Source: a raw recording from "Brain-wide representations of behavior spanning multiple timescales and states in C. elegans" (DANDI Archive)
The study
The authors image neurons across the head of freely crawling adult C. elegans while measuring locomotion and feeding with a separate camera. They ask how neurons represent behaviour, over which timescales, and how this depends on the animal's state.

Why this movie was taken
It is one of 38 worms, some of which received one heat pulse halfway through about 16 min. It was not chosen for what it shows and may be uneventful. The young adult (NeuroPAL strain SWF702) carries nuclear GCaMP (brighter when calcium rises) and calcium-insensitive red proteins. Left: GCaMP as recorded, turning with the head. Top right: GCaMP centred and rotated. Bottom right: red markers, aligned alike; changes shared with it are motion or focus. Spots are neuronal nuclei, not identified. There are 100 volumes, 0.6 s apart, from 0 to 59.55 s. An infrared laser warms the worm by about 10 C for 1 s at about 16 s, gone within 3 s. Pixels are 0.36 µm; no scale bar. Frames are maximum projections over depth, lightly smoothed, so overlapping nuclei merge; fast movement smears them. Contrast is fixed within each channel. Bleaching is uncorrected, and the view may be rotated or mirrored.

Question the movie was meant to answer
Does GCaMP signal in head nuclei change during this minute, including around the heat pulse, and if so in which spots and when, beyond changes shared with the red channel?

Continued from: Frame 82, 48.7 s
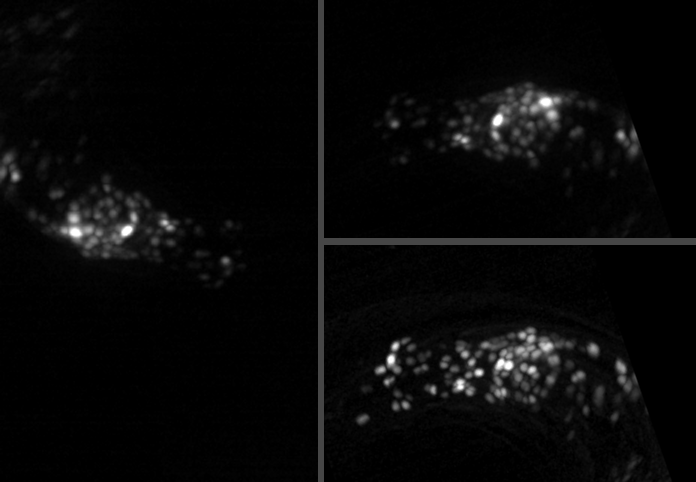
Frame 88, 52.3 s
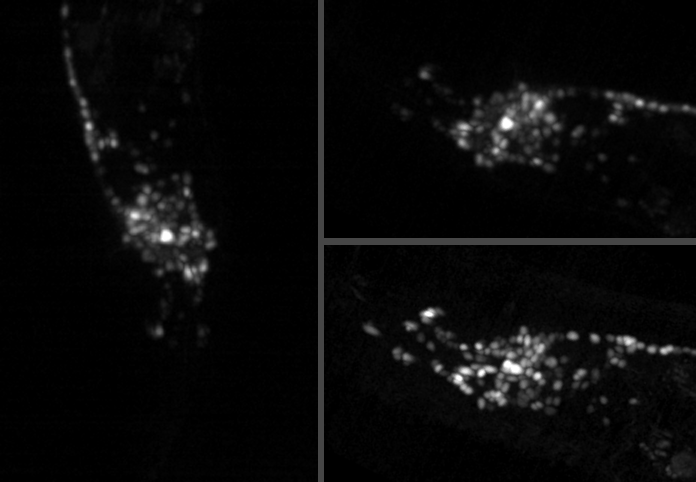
The worm finishes its reversal, which the behaviour record ends at 51.1 s, and starts to turn. Through 49.9 s the cord behind the head still leads and the head swings into line with it, so that by 50.5 s the head points roughly opposite to its direction at 46.3 s. Nuclei stretched lengthwise at 50.5 s suggest fast backward travel, then become compact by 51.7 s as the worm stops backing. By 52.3 s the foremost nuclei curl toward the presumed ventral side while the rear cord stays nearly straight. This front-first bend fits a switch to forward crawling or a turn after reversal, and the record turns forward here.

The neuron at the cluster's rear, cord-side edge changes with it: it is intense through 51.1 s, only slightly weaker at 51.7 s and about a sixth lower by 52.3 s, when nuclei are sharp, though it is still among the brightest. Similar fading followed the end of the first reversal, so this neuron probably follows backward movement more closely than its partner. The anterior neuron still dominates, suggesting a slower state. Near the retrovesicular ganglion, no nucleus of the close pair now clearly stands out.

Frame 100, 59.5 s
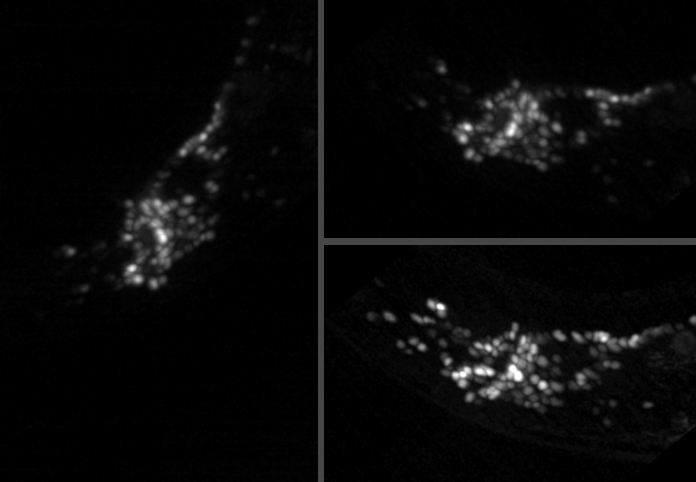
The network is leaving its reversal state as the worm makes a sustained ventral turn. The behaviour record shows forward travel at first, then almost none. The foremost curl at 52.3 s is followed by neck and rear-cord bending, deep by 55.9 s and relaxing by 59.5 s; the head's axis swings through about 100 degrees. This front-first order fits the forward or turning movement, with brief fast motion along the axis near 56.5 to 57.1 s.

The anterior neuron, bright since about 22 s, loses part of its signal from 52.9 s while the red pair beside it persists and nuclei are sharp at 55.9 and 59.5 s. The fall is real but partial: it is still among the brightest nuclei, well above its level before the pulse. In other work AVA calcium also decays slowly after a reversal (PMC8439659). Its rear, cord-side partner fades to its neighbours' level by about 55 s, with a short return near 58.5 s.

The new activity is at the cluster's front edge. Nuclei there brighten as the turn develops, their GCaMP relative to red roughly doubling from 51.7 to 55.9 s, then fall back by 59.5 s. Their red signal is strong but steady, so this is a calcium rise. They were dim in the long reversal, so they may be neurons of forward movement or ventral turning, perhaps head motor neurons. With the pulse some 40 s past, heat need not have ended the reversal state.

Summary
Sensory, inter- and head motor neurons around the nerve ring turn sensations and ongoing state into movement; nuclear GCaMP reports their calcium with a lag. For about the first 12 s the worm crawled forward, bending its head, and a pair of nuclei brightened briefly in a ventral bend (7.8 to 9.6 s). The behaviour record then gives three reversals, 13.8 to 31.9, 34.9 to 38.5 and 41.5 to 51.1 s, and no feeding. The first began about 2 s before the nominal pulse; the worm lurched at 15.0 to 15.6 s. One neuron beside the brightest red pair led from 12.6 s, peaked from 16.8 to about 23 s and was down to half by 26.5 s. Its anterior neighbour climbed from 16.8 s, took over by 22.9 s and stayed bright through later pauses and reversals, dipping near 41 s. A third neuron, at the cluster's rear, ventral-cord edge, climbed from about 17 s, then fell and rose with the reversals. After the last reversal a front-first ventral turn came with a rise in front-edge nuclei.

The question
Largely answered for these spots. GCaMP changes beyond the red channel: the first neuron rises and falls (12.6 to 26.5 s), the anterior one roughly doubles between 16.8 and 22.3 s and is only partly down at 59.5 s, and the rear one more than doubles by 24.1 s, is weak at 39.7 to 41.5 s, strong at 43.9 to 51.7 s and near its neighbours by 55 s. One presumed retrovesicular nucleus rises near 21 s, fades by 31.3 s and rises again from 42 s. Front-edge nuclei double relative to red by 55.9 s. Around the pulse there is no surge; GCaMP in most nuclei dips by roughly a tenth relative to red at 16.2 to 16.8 s, as in two other heated worms, perhaps a temperature effect on the sensor. The first neuron's activity and the reversal precede the nominal pulse, so heat did not clearly start either, though it may have strengthened or prolonged them. The brightest nuclei reach the display limit, so peak sizes are unknown.

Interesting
Activity passes from one neuron to its immediate neighbour within a single reversal, 10 s apart. The first may help to start reversals and the second sustain them. I am confident of the handover, unsure of its meaning. NeuroPAL identification and silencing the first neuron would test it.

The rear neuron follows reversals, dimming when the worm pauses or goes forward, while the anterior one outlasts them by several seconds. They may carry the current movement and a slower reversal-prone state. AVA is known to rise with reversal and decay slowly afterwards (PMC8439659). I am fairly confident that they differ. Aligning unclipped traces to many reversals would test it.

Front-edge nuclei are dim in the long reversal and peak in the final ventral turn. They may belong to a forward or turning group that alternates with the reversal group; confidence is moderate, because several nuclei are pooled. Identified, red-normalised traces across turns would decide.

